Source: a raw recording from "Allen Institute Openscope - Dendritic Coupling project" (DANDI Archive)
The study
Awake, head-fixed mice, free to run on a wheel, view Gabor-patch sequences and natural movies, first regular and in later sessions with pattern violations. A dual-beam two-photon mesoscope images two depths at once to ask whether coupling between apical dendrites and somata depends on how well visual input matches predictions.

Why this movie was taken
It is one excerpt of many sessions, not chosen for its content. Female mouse 621602 (Rbp4-Cre;Camk2a-tTA;Ai93, 166 days), posteromedial visual area. GCaMP6f in layer 5 pyramidal neurons brightens as calcium rises with activity. Left: nominal depth 16 µm, aimed at apical dendrites; right: 307 µm, aimed at cell bodies. Bright cells can ghost at the same spot in the other panel (crosstalk). 160 frames, 0 to 42.55 s, about 0.27 s apart, each averaging 3 raw frames (11.2 Hz), so fast events are blurred. Authors motion-corrected and denoised; contrast is fixed but separate for each panel (gamma 0.7). Four 0.3 s Gabor images then 0.3 s blank repeat every 1.5 s throughout; surprise sequences at 7.9-10.6 and 30.4-34.6 s. Mean running is 0-2 cm/s except 5 cm/s at about 19-21 s. Scale not recorded; orientation may be rotated or mirrored.

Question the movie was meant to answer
Does activity in each plane change over time, and does any change relate to surprise sequences, running or the other plane?

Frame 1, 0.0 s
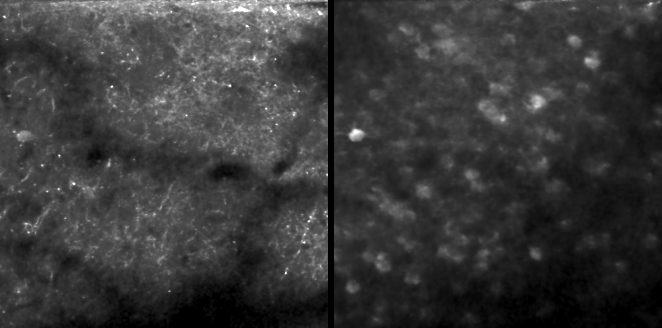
Layer 5 pyramidal neurons are being sampled at two levels of the same cortical column. Their apical tufts spread through layer 1, where, from other work, long-range feedback arrives, while the cell bodies integrate tuft input with more local and feedforward drive. Somatic spikes can travel back up the apical trunk, and strong tuft input can trigger dendritic calcium spikes that promote burst firing. GCaMP6f reports calcium from either source, so the experiment asks whether the two compartments change their coupling when a visual sequence breaks its expected pattern.

At the start, during regular Gabor images and little running, the superficial plane holds a dense mesh of fine processes with bright puncta and short segments, probably tuft branches cut at various angles. Dark bands through it are probably surface blood vessels blocking light, so they do not mark silent tissue. The deep plane holds scattered somata, a few much brighter than the rest; some have dim centres, as expected when GCaMP stays out of the nucleus. The round patch among the dendrites matches the brightest soma's position and is probably crosstalk.

One frame cannot separate firing from high resting calcium or strong expression, nor assign any tuft to its soma; later changes must do that.

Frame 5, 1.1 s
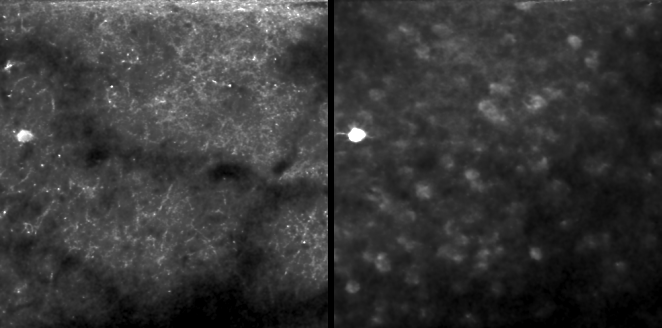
The brightest layer 5 neuron probably fires a burst: its soma is steady to 0.5 s, rises slightly at 0.8 s, then roughly doubles within one frame by 1.1 s as the short processes leaving it, probably basal dendrites, stand out more clearly. Calcium entering through voltage-gated channels during spikes would produce such a jump. The round patch in the superficial plane brightens with it, strengthening the crosstalk reading.

A small branched segment elsewhere among the dendrites also lights up at 1.1 s, with no bright soma at its matching deep position, so it is probably real tuft calcium. It could belong to the bursting neuron, but one coincidence cannot show this or which compartment led.

Meanwhile several other somata and a string of tuft puncta fade, mostly by 0.5 s. They were probably finishing earlier transients as calcium was cleared, so part of their initial brightness was activity. All this occurs during regular images and little running, so surprise is not needed.

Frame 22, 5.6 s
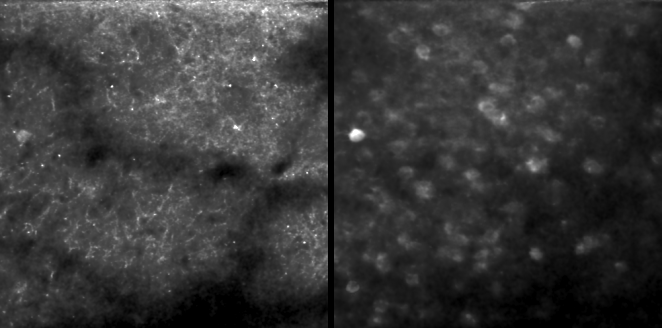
The brightest layer 5 neuron is recovering from its probable burst, and activity passes to other cells. Its soma and basal processes peak at about 1.3 s and dim by 5.6 s. The soma saturates the display, but its unsaturated crosstalk patch loses half its rise by about 2.1 s, then fades slowly over several more seconds. GCaMP6f usually decays within about a second, so the slow tail probably means tapering firing or slow clearance of a large calcium load; unusually high indicator expression could add to it.

Other neurons fire at different moments: three somata brighten between 4.3 and 4.8 s and are dimmer by 5.6 s, when a different scattered set is brighter. The tuft branch from 1.1 s is dark by 1.9 s, and another is lit from 3.7 to about 4.3 s. At 5.6 s a star-shaped tuft segment lights in the same frame as a soma well to one side of it. That offset excludes simple crosstalk and allows a shared parent, though one coincidence proves nothing. Because all this happens before the first surprise and with little running, it sets the baseline variability.

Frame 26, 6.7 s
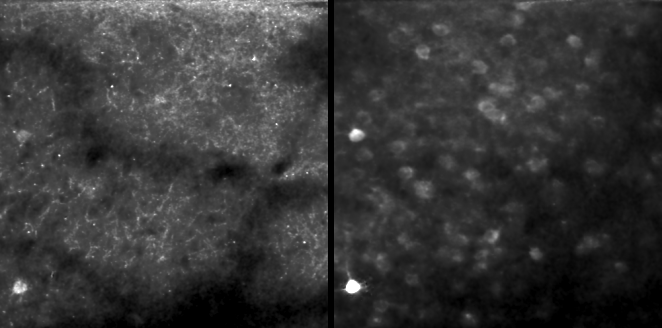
A second layer 5 neuron probably fires a sustained burst. Its soma is a dim ring through 5.9 s, brightens slightly by 6.2 s, then sharply by 6.4 s, and saturates by 6.7 s as its proximal dendrites stand out. GCaMP6f responds to a single spike faster than this, so the climb over about half a second probably reflects calcium adding up over many spikes. Its dim start makes unusually high expression an unlikely cause. The round patch at its matching position among the dendrites brightens in step, as crosstalk would, so it is not evidence of tuft coupling.

The soma that rose with the star-shaped tuft segment at 5.6 s peaks near 5.9 s and is still bright at 6.2 s, when the segment has gone dark. Thin branches usually lose calcium signal faster than somata (PMC6974354), so a shared parent stays possible. Several other somata, one of them strongly, brighten around 6.2 to 6.4 s and are mostly fading by 6.7 s, yet almost no tuft calcium appears with them. In visual cortex about 40% of layer 5 somatic events fade before reaching the tuft (PMC6974354), which would explain this. Surprise has not begun, so even the large event belongs to baseline.

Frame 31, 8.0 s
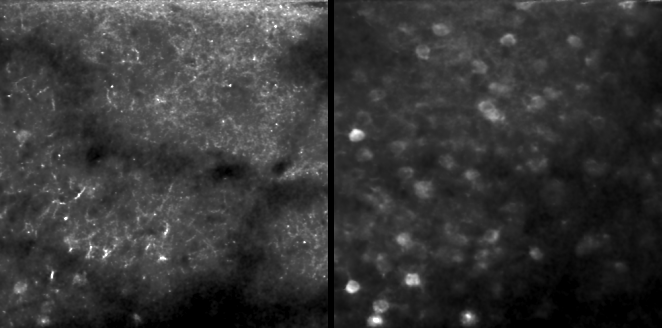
Layer 5 now shows its most widespread dendritic event so far. Several separate tuft segments light together by 7.8 s, and a second group joins by 8.0 s nearby and closer to the field edge. Their clustered, near-synchronous onset suggests calcium entering many branches of a few tufts, through dendritic spikes or backpropagating bursts. Their thin shapes argue against crosstalk, unlike the faint round patches matching bright deep somata.

Several somata brighten by 7.8 s, mostly near one edge of the field. By 8.0 s some of these are brighter still and others nearby have joined. The two layers are therefore active together, but frame averaging hides which leads, and parentage stays unknown. The first tuft signal appears at about the 7.9 s start of the surprise sequence, too early to attribute to surprise; in related Gabor studies the unexpected image is the fourth of the sequence (PMC10192216).

Earlier, one soma peaks at 7.5 s and fades, while the second bursting neuron loses its visible processes and dims as calcium clears.

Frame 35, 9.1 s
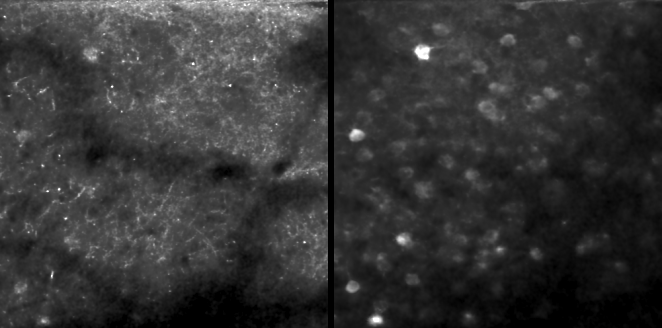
The widespread tuft event splits into two groups, so calcium did not rise and fall as one unit. The branches that lit first fall to about half by 8.3 s and are dark by 8.6 s. The group that lit at 8.0 s peaks at 8.3 to 8.6 s and mostly fades by 9.1 s. In visual cortex, sibling tuft branches of one layer 5 neuron nearly always move together, and only about 3% of events are confined to one branch (PMC6974354), so at least two parent neurons are likelier than separate branch events. One soma near the field edge follows the early group's rise and fall, and two others, peaking at 8.3 to 8.6 s, follow the late group. These are candidate parents only, because so many cells were active at once.

Another soma brightens sharply at 8.3 s and declines nearly to its starting level by 9.1 s, as expected for a brief burst. A third cell stays a dim ring through 8.8 s, then saturates by 9.1 s with a proximal process standing out, probably from a strong burst. Its matching round patch among the dendrites is probably crosstalk.

If the sequence began at 7.9 s, this burst falls near its fourth, possibly unexpected image. Similar bursts occurred before any surprise, so one coincidence is weak evidence.

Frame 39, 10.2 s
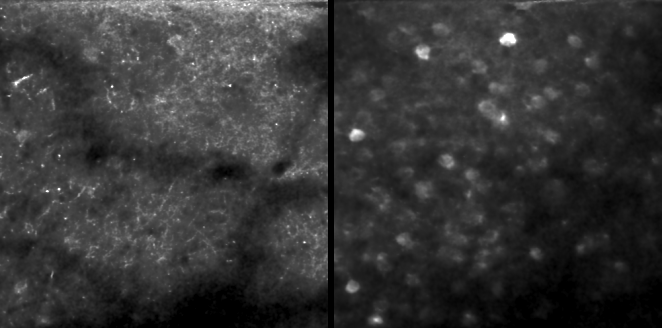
Strong firing passes from one layer 5 neuron to another. The soma that burst at 9.1 s stays saturated through 9.4 s, then dims steadily to 10.2 s, and its proximal process fades as calcium is cleared. The soma that fired briefly at 8.3 s is a dim ring again through 9.6 s, then brightens sharply at 9.9 s and saturates by 10.2 s, probably from a second and larger burst; the round patch appearing above it is probably crosstalk. Weaker transients peak in other somata at 9.4 to 9.9 s, and new ones appear at 10.2 s.

Tuft calcium follows separate timing: a long branch lights by 9.4 s and is nearly gone by 9.9 s, before the new burst saturates, while another cluster near the field edge stays lit through 10.2 s. No parent cell can be assigned.

The 2.7 s surprise window fits two sequences, with fourth images near 8.8 and 10.3 s. The returning cell's rises at 8.3 and 9.9 s both come near the second image, before the fourth, which weakens a simple surprise explanation.

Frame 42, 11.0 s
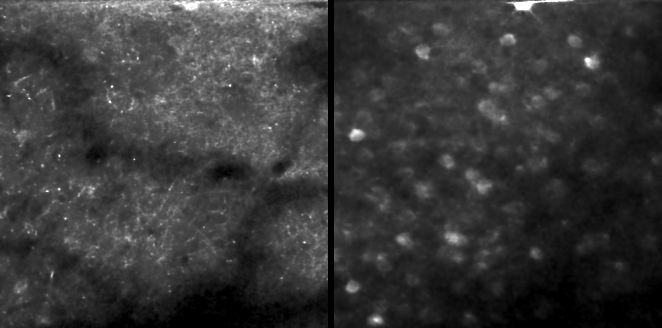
Two more layer 5 neurons probably fire bursts as the previous one recovers. One lies at the field edge and is only partly imaged. It brightens slightly by 10.4 s, then strongly through 10.7 and 11.0 s, when processes leaving its soma stand out. The other rises slightly by 10.4 s, nears saturation by 10.7 s and stays there, which suggests continued spiking. Patches brighten at both matching positions among the dendrites, probably as crosstalk. The 9.9 s burst cell dims through 11.0 s as calcium is cleared. Weaker transients peak in other somata at 10.4 s, and new ones appear at 10.7 and 11.0 s.

The bright tuft segment holds through 10.4 s and largely fades by 11.0 s, while the bursting somata climb, so it does not track them. Another tuft cluster brightens at 10.7 s and is weaker by 11.0 s.

The steepest somatic rises fall around the inferred fourth image at 10.3 to 10.6 s. That timing fits a surprise response, but comparable baseline bursts make chance equally plausible.

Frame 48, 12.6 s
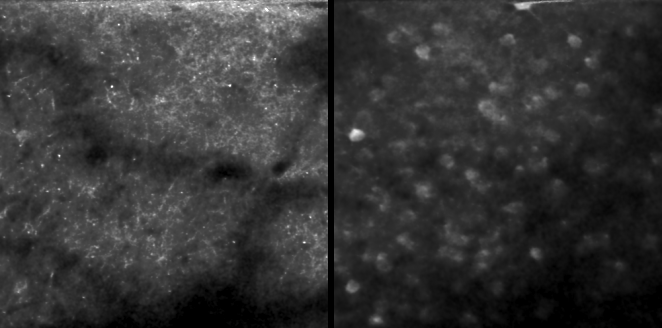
Layer 5 moves into a recovery phase after the surprise window, with most active somata clearing calcium and few strong bursts replacing them. The partly imaged edge neuron stays near saturation to 11.2 s, then dims through 12.6 s; its processes fade, and its patch among the dendrites sinks most of the way back with it, as crosstalk would. The other recent burster is already dimmer by 11.2 s and keeps falling, so its strong spiking probably ended near 11.0 s.

One neighbour runs against this trend: its soma is a faint ring at 11.0 s, brightens at 11.2 s, peaks at 11.5 s and is nearly back by 12.6 s, consistent with a short burst. This begins after the surprise sequences end, so a direct response is unlikely, though a delayed effect remains possible. Another soma drops sharply after 11.2 s.

Tuft calcium also subsides: one cluster fades after 11.2 s, while a small segment elsewhere lights at 11.5 to 11.8 s and then fades. Both planes quieten, but earlier lulls and ordinary decay could explain this without altered coupling.

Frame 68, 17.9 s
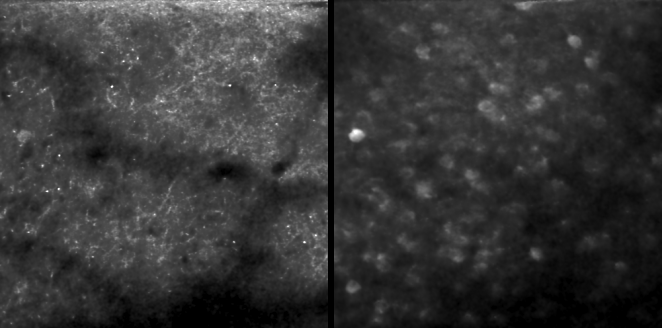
Layer 5 returns to brief, staggered bursts after the surprise window, while images are regular and running is low. By 13.4 s several separate somata have brightened together, which suggests shared drive, and most are back near their starting level by 14.5 s. Another soma then rises at 13.9 s and saturates by 14.2 s with a proximal process standing out, probably from a strong burst, and has dimmed considerably by 15.3 s. Its close neighbour, active at 13.4 s, brightens again at 16.3 and 17.1 s, so its firing recurs without surprise. Another soma fires at 16.6 s.

Genuine tuft calcium probably appears elsewhere. The edge cluster seen lit during the surprise window lights again at 14.5 s and more weakly near 17 s, so its activity needs no surprise. Two more distant puncta rise with it both times but fade more slowly. A shared parent outside the imaged field would explain tuft signals that return together without a bright soma below. A separate cluster peaks near 15.0 s, and a branched segment flashes at 15.5 to 15.8 s just after the soma beneath it has dimmed, so crosstalk is unlikely there. The planes remain active without a clear one-to-one match.

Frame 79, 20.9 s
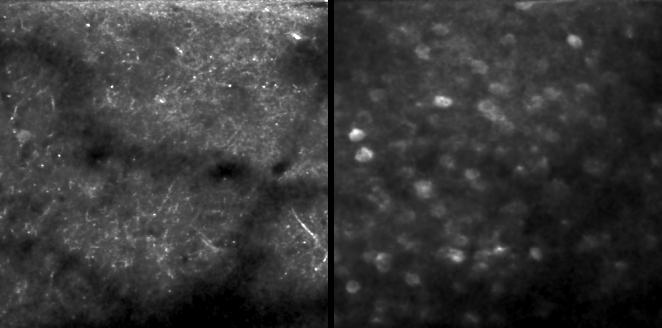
Layer 5 becomes more active in both planes late in this running bout, with several tufts and somata recruited together. Two somata start to brighten by 18.7 s, around or just before running starts, and peak at 19.0 s; the smaller one is already fading by 19.3 s, as after a short burst. Overall calcium then stays flat until about 20.1 s and climbs by 20.9 s. One soma peaks at 20.3 s and is nearly back to its starting level by 20.9 s, when two previously dim somata light strongly.

Among the dendrites, short segments light from 20.3 s, two of them in step with a soma that peaks at 20.6 s. A long branch, faint before, brightens sharply by 20.9 s. Its thin shape and the lack of a bright soma below argue against crosstalk.

In visual cortex, cholinergic axons signal locomotion and can raise layer 5 responsiveness (PMC11281783), and noradrenergic axons also track movement and arousal (PMC10238096), so both may contribute here. Cells hold their positions throughout, so tissue movement is not the cause. Still, a similar event occurred near 8 s with little running, and regular images rule out a surprise trigger.

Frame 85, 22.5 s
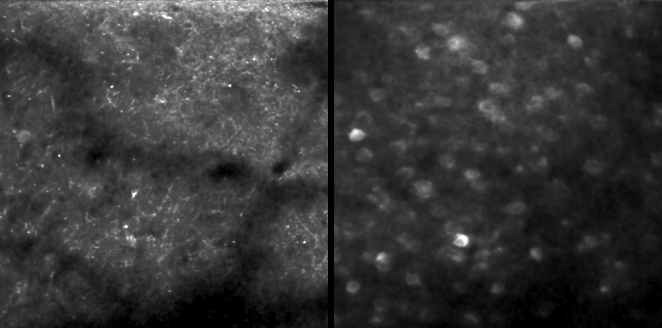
The recruitment seen late in the running bout peaks and then breaks into staggered bursts. Average calcium reaches its highest level so far in the superficial plane at 21.4 s and is similarly high in the deep plane through 21.7 s, around the end of running. Tuft calcium moves between branch groups: the long branch holds to 21.1 s and fades sharply by 21.4 s, as a second branch stays bright and several distant segments light up. Most of these fade by 21.7 to 21.9 s. Since sibling tuft branches usually act together (PMC6974354), this sequence favours separate parent neurons over one tuft-wide spike.

Two somata bright at 20.9 s dim together by 21.4 s. Another jumps at 21.1 s, in the same frame as the second branch, and declines slowly; one shared onset cannot establish parentage. Others peak around 21.7 to 21.9 s. One neuron then probably bursts, its soma rising at 22.2 s and saturating by 22.5 s. Tuft puncta near its matching position light from 22.2 s. They are offset from the soma, so crosstalk does not easily explain them, and they could be its own tuft, but the patch directly above it may be crosstalk.

Lingering arousal could sustain this activity, yet similar bursts occurred with little running.

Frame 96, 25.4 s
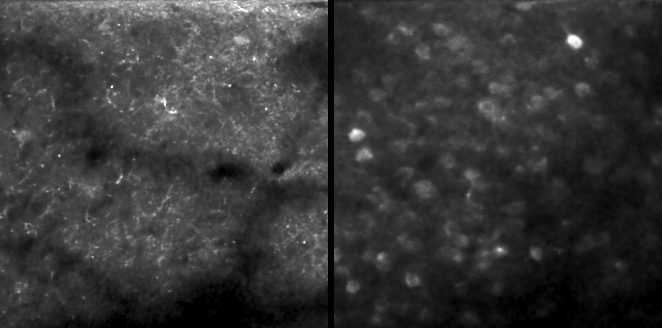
Layer 5 passes through a run of short, staggered bursts, falls quiet, then becomes active again. The neuron that saturated at 22.5 s is much dimmer by 23.0 s, and the offset tuft puncta vanish with it, modestly strengthening the idea that they are its own tuft. Two other somata are bright at 23.0 s and dimmer by 23.5 s, when a third lights strongly with two small offset tuft segments, and then dims by 24.1 s. These quick falls suggest brief bursts followed by calcium clearance.

A branched tuft segment above one of the 23.0 s somata brightens with it. This is real dendritic calcium rather than crosstalk: the soma lit strongly at 20.9 s while the segment stayed dark, and at 15.5 to 15.8 s the segment flashed after the soma had dimmed. That loose pairing also weakens the case that this soma is its parent.

Few somata or branches are active at 24.1 to 24.4 s. By 25.4 s the soma that burst at 14.2 s saturates again with a process visible; its overlying patch is probably crosstalk. A star-shaped tuft cluster and a thin deep dendrite light in the same frame, without equally bright somata beside them. Regular images and low running explain neither the lull nor this recovery.

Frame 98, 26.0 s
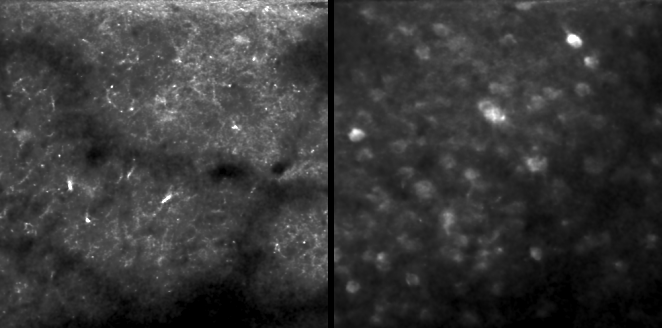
Layer 5 recruitment continues but passes to different cells and branches. A soma beside a ring-shaped neighbour brightens by 25.7 s and further by 26.0 s, probably as spikes accumulate calcium. By 26.0 s, three more somata scattered across the field also brighten, one with a proximal process standing out. The neuron that saturated at 25.4 s stays bright, while the deep dendrite fades, consistent with calcium clearance.

Tuft activity also moves. The star-shaped cluster bright at 25.4 s largely fades by 25.7 s, just as the soma roughly beneath it climbs. That order argues against simple backpropagation from this soma; the deep dendrite, which lit and faded with the cluster, is a better candidate for the same neuron. The separate star-shaped segment that lit with an offset soma at 5.6 s lights again at 26.0 s, and so does the same soma. A repeat after 20 s makes a shared parent probable. Elsewhere, two short segments and a longer branch light at 25.7 s and brighten sharply by 26.0 s, with no bright soma directly below, so crosstalk is unlikely. The planes are active together without surprise or notable running, so this remains baseline variability.

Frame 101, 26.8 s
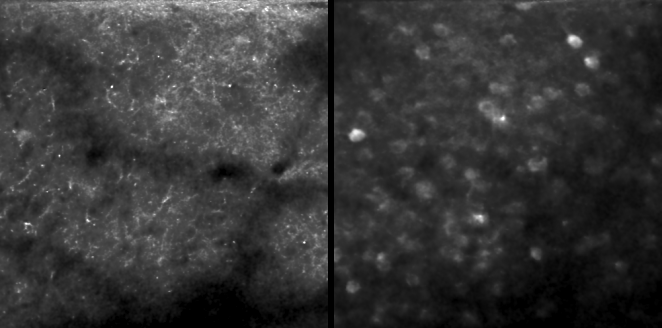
Layer 5 activity moves on again, and the cells and branches recruited around 26 s mostly clear their calcium. The soma beside the ring-shaped neighbour drops by 26.2 s, so its burst was short, while a compact spot at its edge brightens, then weakens by 26.8 s. That opposite timing suggests the spot belongs to another neuron, perhaps an apical trunk crossing the plane. The soma that pairs with the star-shaped segment peaks at 26.2 s and fades through 26.8 s, and the segment falls with it, though sooner. A previously dim, compact structure lights by 26.5 s and strengthens by 26.8 s, probably a neuron beginning to fire. Two other bright somata decline steadily.

Tuft calcium also subsides. The two short segments and the longer branch stay bright at 26.2 s and then fall together, at slightly different rates, through 26.8 s. Their common onset and decline fit branches of one neuron. A distant branch, also seen near 3.7 s, is already lit by 26.2 s and weakens by 26.8 s, so its activity overlaps theirs rather than replacing it. No comparably bright soma lies beneath it, so crosstalk is unlikely. Regular images with little running give none of this an obvious external trigger.

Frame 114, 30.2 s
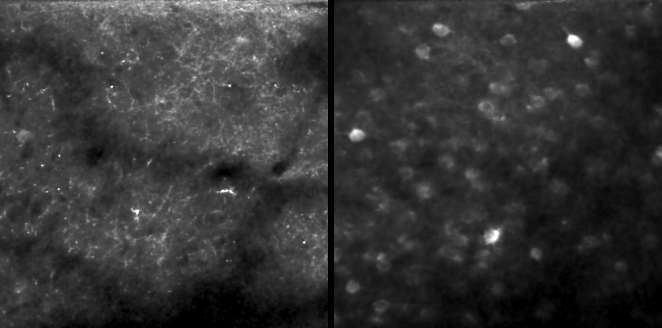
One layer 5 neuron and two tuft segments now show a clear sign of belonging together. A soma low in the field and two separate branches, both offset from it, brighten together from 28.4 s, weaken by 29.2 to 29.7 s, then light together again at 30.2 s as the soma saturates. The repeated pairing and positions away from the soma argue against crosstalk, so a shared parent is probable. Near 6.2 s the same soma brightened somewhat less and both branches stayed dark. In visual cortex weaker somatic events often fail to reach the tuft, whereas high-frequency bursts or strong tuft input engage both (PMC6974354), so this fits one neuron too. Frame averaging hides which compartment led.

The star-shaped tuft cluster lights again at 27.6 to 27.8 s with the thin deep dendrite, as both did at 25.4 s. The spot beside the ring-shaped neighbour flashes too, but it had peaked at 26.2 s without the cluster, so it is the weaker match. The edge tuft cluster and its two slower puncta return at 27.8 to 28.6 s.

Another soma bursts at 28.1 s, and two more light by 29.4 to 29.7 s and dim by 30.2 s; the round patch matching one is probably crosstalk. All of this precedes the 30.4 s surprise window, so it needs no surprise.

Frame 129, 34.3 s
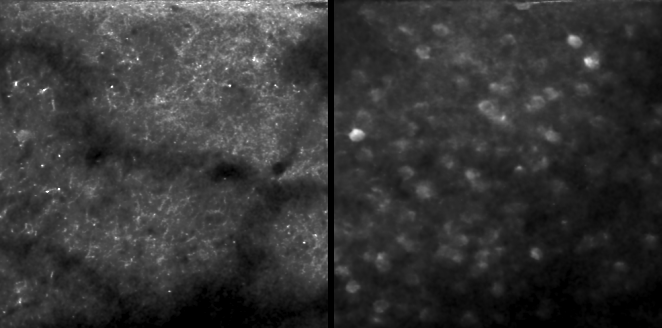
Layer 5 is quieter in both planes through most of this surprise window, with brief transients in a changing set of cells. The soma and two tuft segments that peaked together decline together: the segments are dark by 31.0 s, while the soma becomes a faint ring by 31.6 s. Dendritic calcium signals usually decay faster than somatic ones (PMC6974354), so a shared parent remains plausible.

A second candidate pair appears: a ring-shaped soma near the field edge and small tuft spots offset from it brighten together weakly at 30.5 s and strongly at 32.6 to 32.9 s. The same soma and spots also lit at 7.8 s, so a shared parent is probable.

Three sequences fit the window, with fourth images inferred near 31.3, 32.8 and 34.3 s. Two somata light by 31.3 to 31.6 s and another two by 34.3 s. The pair's two events fall at different points of the sequence, and mostly different cells respond each time, which argues against a repeated surprise response. The last coincides too closely with image onset to attribute to surprise.

Tufts recover later. The recurring edge cluster and its distant puncta light from 33.2 s and persist at 34.3 s without a bright soma below, as they did during regular images.

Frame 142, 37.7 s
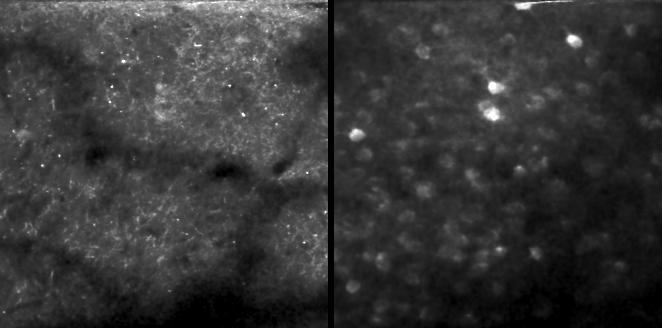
Layer 5 quietens as the surprise window ends, then returns to staggered bursts during regular images and little running. Two somata bright at 34.3 s fade by 35.3 to 35.9 s, and the recurring tuft segments and puncta dim at different rates, one lasting to about 36.7 s. A partly imaged edge neuron, probably the one that burst near 11 s, brightens by 35.9 s and saturates at 36.1 to 36.4 s, with a likely crosstalk patch, before dimming by 37.7 s. Its return weakens any special link to surprise.

A small soma peaks at 36.9 s and fades, while the neuron that burst at 14.2, 25.4 and 29.4 s saturates again at 37.5 s. Two neighbours, one beside the ring-shaped cell, then light strongly: that one rises first, at 37.5 s, and the other jumps at 37.7 s. Their close timing suggests common or recurrent input, though chance remains possible. The diffuse patches above both are probably crosstalk. A short tuft branch and distant puncta light by 37.7 s, in the same frame as the second neighbour but away from it, so these are probably dendritic signals and may be its own, though parentage is unproven.

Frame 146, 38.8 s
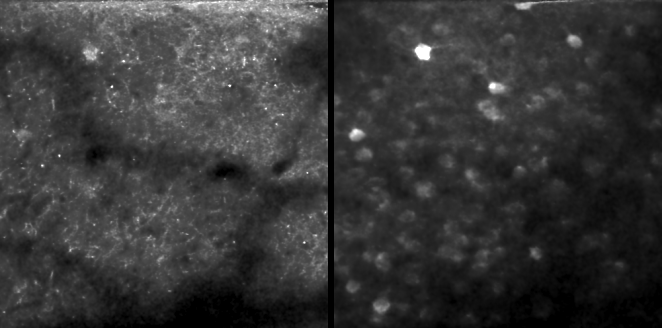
Layer 5 hands strong firing from one neuron to another, with no surprise or notable running. The two neighbours that lit together by 37.7 s now diverge: the one beside the ring-shaped cell drops by 38.0 s, while the other saturates through 38.3 s and dims by 38.8 s. Any shared drive was therefore brief, or their co-activation was chance. The round patch over the second cell rises and falls with it, strengthening the crosstalk reading. A short tuft branch and a smaller segment, both away from that patch, also peak with it at 38.0 s and weaken sooner, so they could be its tuft, though one event cannot prove it.

Farther away, the soma that burst at 9.1 s is a dim ring through 38.3 s, brightens sharply at 38.5 s and saturates by 38.8 s with a proximal process visible, probably a burst adding calcium over many spikes. It burst in the first surprise window and now without surprise, so its firing does not require surprise. Its matching patch is probably crosstalk.

The ring-shaped soma low in the field lights at 38.8 s with the offset tuft spot that also accompanied it at 7.8, 30.5 and 32.6 s. A fourth coincidence makes a shared parent more probable. Other short segments light at 38.8 s without a matching bright soma.

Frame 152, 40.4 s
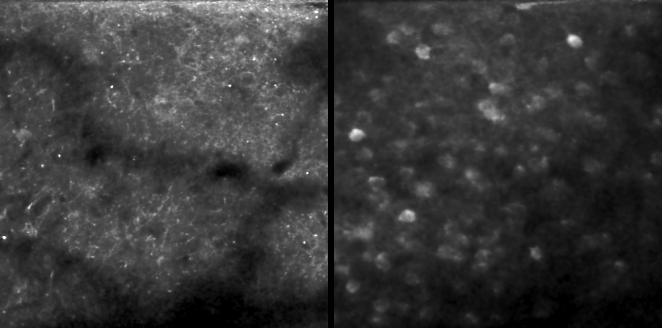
Layer 5 again passes activity between neurons during regular images and little running. The burst neuron stays saturated to 39.1 s, then returns to a bright ring by 39.6 s while its proximal process and overlying patch fade. Spiking therefore probably ended near 39.1 s, and calcium cleared at a rate typical of GCaMP6f.

The soma low in the field stays bright at 39.1 s and drops by 39.3 s. The short tuft segments at the far side of the field that lit with it do the same, but they are probably not its own: they lit at 21.1 to 21.4 s while this soma was quiet, and stayed dark during its three earlier transients. Shared timing alone is therefore a poor guide to parentage here.

A flattened soma brightens at 39.6 s, peaks at 39.9 s and fades, while another jumps from a dim ring within one frame at 40.1 s, probably a brief burst. A third, already bright, strengthens around 39.9 s. Tuft segments and puncta near one edge light only at 40.4 s, as a diffuse soma nearby starts to brighten. They lie away from its matching position, so they are probably dendritic signals, and it is one possible parent.

